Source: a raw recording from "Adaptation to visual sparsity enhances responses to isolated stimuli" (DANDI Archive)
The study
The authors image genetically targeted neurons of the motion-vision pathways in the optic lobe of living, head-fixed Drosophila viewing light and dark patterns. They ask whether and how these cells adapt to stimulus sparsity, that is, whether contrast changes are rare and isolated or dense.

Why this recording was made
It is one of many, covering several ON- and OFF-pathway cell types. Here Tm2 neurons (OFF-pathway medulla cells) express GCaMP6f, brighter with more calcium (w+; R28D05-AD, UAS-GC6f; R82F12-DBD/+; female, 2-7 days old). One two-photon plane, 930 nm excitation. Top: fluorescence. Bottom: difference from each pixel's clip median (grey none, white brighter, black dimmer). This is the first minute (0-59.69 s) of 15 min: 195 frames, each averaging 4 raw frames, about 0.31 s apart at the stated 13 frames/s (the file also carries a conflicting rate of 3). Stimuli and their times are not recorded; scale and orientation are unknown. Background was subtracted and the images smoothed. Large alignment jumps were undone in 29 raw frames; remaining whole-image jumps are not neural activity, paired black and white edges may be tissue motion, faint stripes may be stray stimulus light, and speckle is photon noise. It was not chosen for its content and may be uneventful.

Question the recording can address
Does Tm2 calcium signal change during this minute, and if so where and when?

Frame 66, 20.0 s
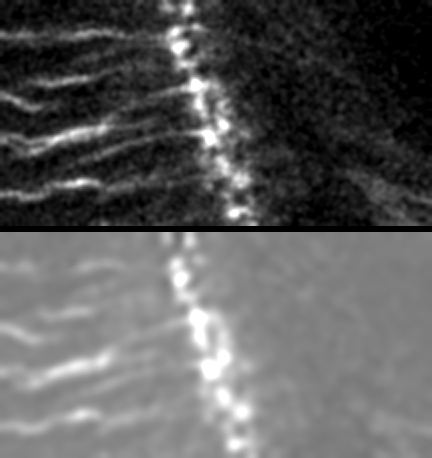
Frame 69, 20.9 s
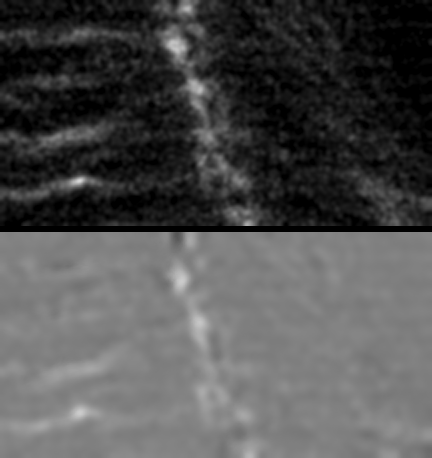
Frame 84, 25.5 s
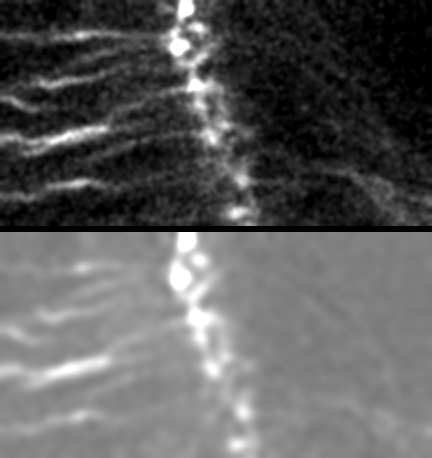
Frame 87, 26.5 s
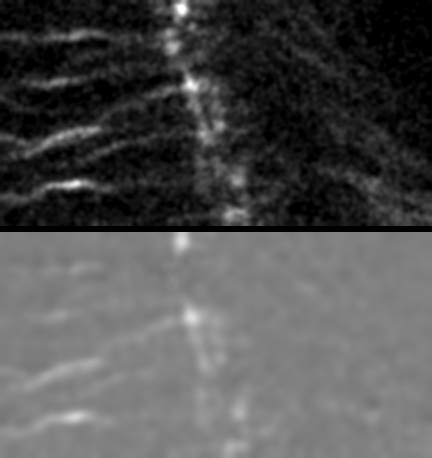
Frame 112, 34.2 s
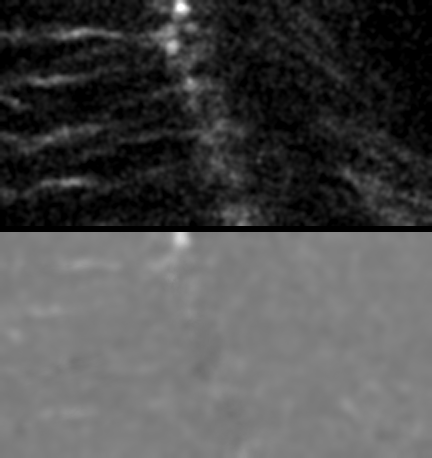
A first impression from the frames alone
Whether shafts lead or lag arbors may depend on sweep direction. Seen: before near-to-far events, shafts tend to brighten a frame ahead of the middle or far arbors (19.7 s; 44.0 s with the middle arbors still dim; 56.3 s with the far half still dark). In far-to-near events, far-end shafts tend to peak a frame after their arbors (25.8, 37.8 and 50.2 s). The summary concluded there is no fixed order; sorting by direction may reveal one. Inference: a sign flip would mean shaft and arbor at the same place along the band view different points in space, for example because an oblique plane cuts different cells or the layers receive spatially offset input. It would argue against slow clearance in shafts. Counterexample: one neurite also lingers at 20.9 s after a near-to-far event. The lag is only one averaged frame.

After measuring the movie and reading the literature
Slanted neurites reverse timing when sweep reverses
Nerve fibres beside a band of endings tend to light up before the endings level with them when activity sweeps one way and after them when it sweeps back, at least partly because the fibres slant and join endings further up the band.

What could not be tested comes first: there is no stimulus record, no receptive field map, no single-cell label and no unaveraged data. The timing is seen; its cause is inferred.

Tm2 cells each respond to a small part of the visual world, and neighbours in the band serve neighbouring parts. In this minute nine waves cross the band, alternating in direction in 9 of 9. A second Tm2 fly has events at nearly the same frames, so a repeated back-and-forth stimulus is likely.

The first reader's suspicion holds. Against the band at the same height, five shafts rise on average 0.25 frame early in near-to-far waves and 0.16 frame late in the reverse (9 events, p=0.016; p=0.024 unregistered). Without the event beside the tissue jump, all six timing variants agree (8 events, p=0.018-0.036); with it, centroid and background-subtracted half-rise do not. Singly, 3 of 5 shafts change sign. The effect repeats in rec_16123763 (-0.48/+0.58, p=0.016), but not after background subtraction; rec_16123758 has the same sign but too few sweeps.

A plain reason accounts for much of it. The shafts slant, so a shaft and the endings level with it usually belong to different cells. Timing stripes run along the slanted neurites in 3 of 3 Tm2 movies, and an oblique shift predicts shaft timing better than a level one in 3 of 3. Comparing with the traced ending height reduces the flip in 9 of 11 shafts, and the direction difference is nearly constant along 3 of 5 traced neurites.

It does not account for everything. A smaller flip of the same sign remains in 10 of 11 shafts (pooled p=0.018 and 0.024 in two flies), the cancelling height lies beyond the traced one in 8 of 8 testable shafts, and 2 of 5 neurites drift as they enter the band. Wide arbor regions, hand tracing and neurites leaving the plane could produce this; so could a true offset between parts of one cell, which I rate at 15%. Slow clearance as the main cause would keep one sign and is not supported.

Averaging four raw frames blurs the lag but treats both directions alike; saturation may disturb peak times; one minute of 15 is seen.

The record's abstract does not mention this and the paper could not be read. The nearest opened paper, PMC8371135, shows confined OFF fields in Tm2 terminals, from which ordered sweeps follow. What is left is a measured, largely expected consequence of slanted anatomy, and a caution: regions drawn straight across slanted fibres mix cells.

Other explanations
1. Shaft and arbor of one cell truly differ in the place or timing they report: about 15%. For: residual flip in 10 of 11, drift along 2 of 5 neurites. Against: 3 of 5 neurites constant; S3 next to the band within 0.01 and 0.12 frame of its arbor.
2. Haze or mixing of neighbouring cells in shaft or arbor regions: about 10% as main cause. For: background subtraction removes significance in rec_16123763. Against: in the main movie all variants without event 44 survive subtraction.
3. Slow clearance or one fixed compartment delay as the main cause: under 5%, since it predicts one sign in both directions. A fixed part is possible in S1 (latency -0.31 frame) and S4.
4. Registration, averaging, display or excerpt: under 5% for the sign flip. It survives without registration. Four-frame averaging blurs 0.2-0.6 frame lags but is the same for both directions. Median projection is not used for timing. Display saturation clips peaks at some events (up to 754 pixels) and may distort peak times. Only one minute of 15 is seen.

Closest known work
Nearest, opened: PMC8371135 (passages read). GCaMP6f in Tm1, Tm2, Tm4, Tm9 axon terminals; Tm neurons respond to OFF bars in a confined region. Same cell type and indicator; orderly sweeps across neighbours follow from it. Differs: terminals, no shaft-arbor lag by direction in passages read.
PMC13211874 (passages read): C2/C3 in several medulla layers, similar kinetics. Compares parts of columnar cells; other cells, flashes.
PMC5582866 (passages read): states that the optic lobe neuropils are columnar and retinotopic; T4/T5 direction tuning. No shaft-arbor comparison in passages read.
PMC2876097 (search abstract only): local dendritic responses in wide-field fly cells.
Left as new: only the measured lag flip in slanted Tm2 shafts, expected from retinotopy plus obliquity. That opposed sweeps separate position from delay is established knowledge.

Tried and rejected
First registration failed on an argument. Zero-lag correlation was too broad to place deeper shafts. Centroid with event 44 kept was not significant. Regression of shaft time on sweep speed gave biased control heights (A212 at 181, A137 at 158), and placed S1, S2 and S3 nearer than their traced arbors. First rec_16123763 map had an unsuitable colour range, redone. First slope fits used different pixels, repeated on matched pixels. The zero-flip search failed in rec_16123758 (missing values at some heights) and is not used. Selecting S2, S3 and S3b was post hoc, so all five shafts are reported.

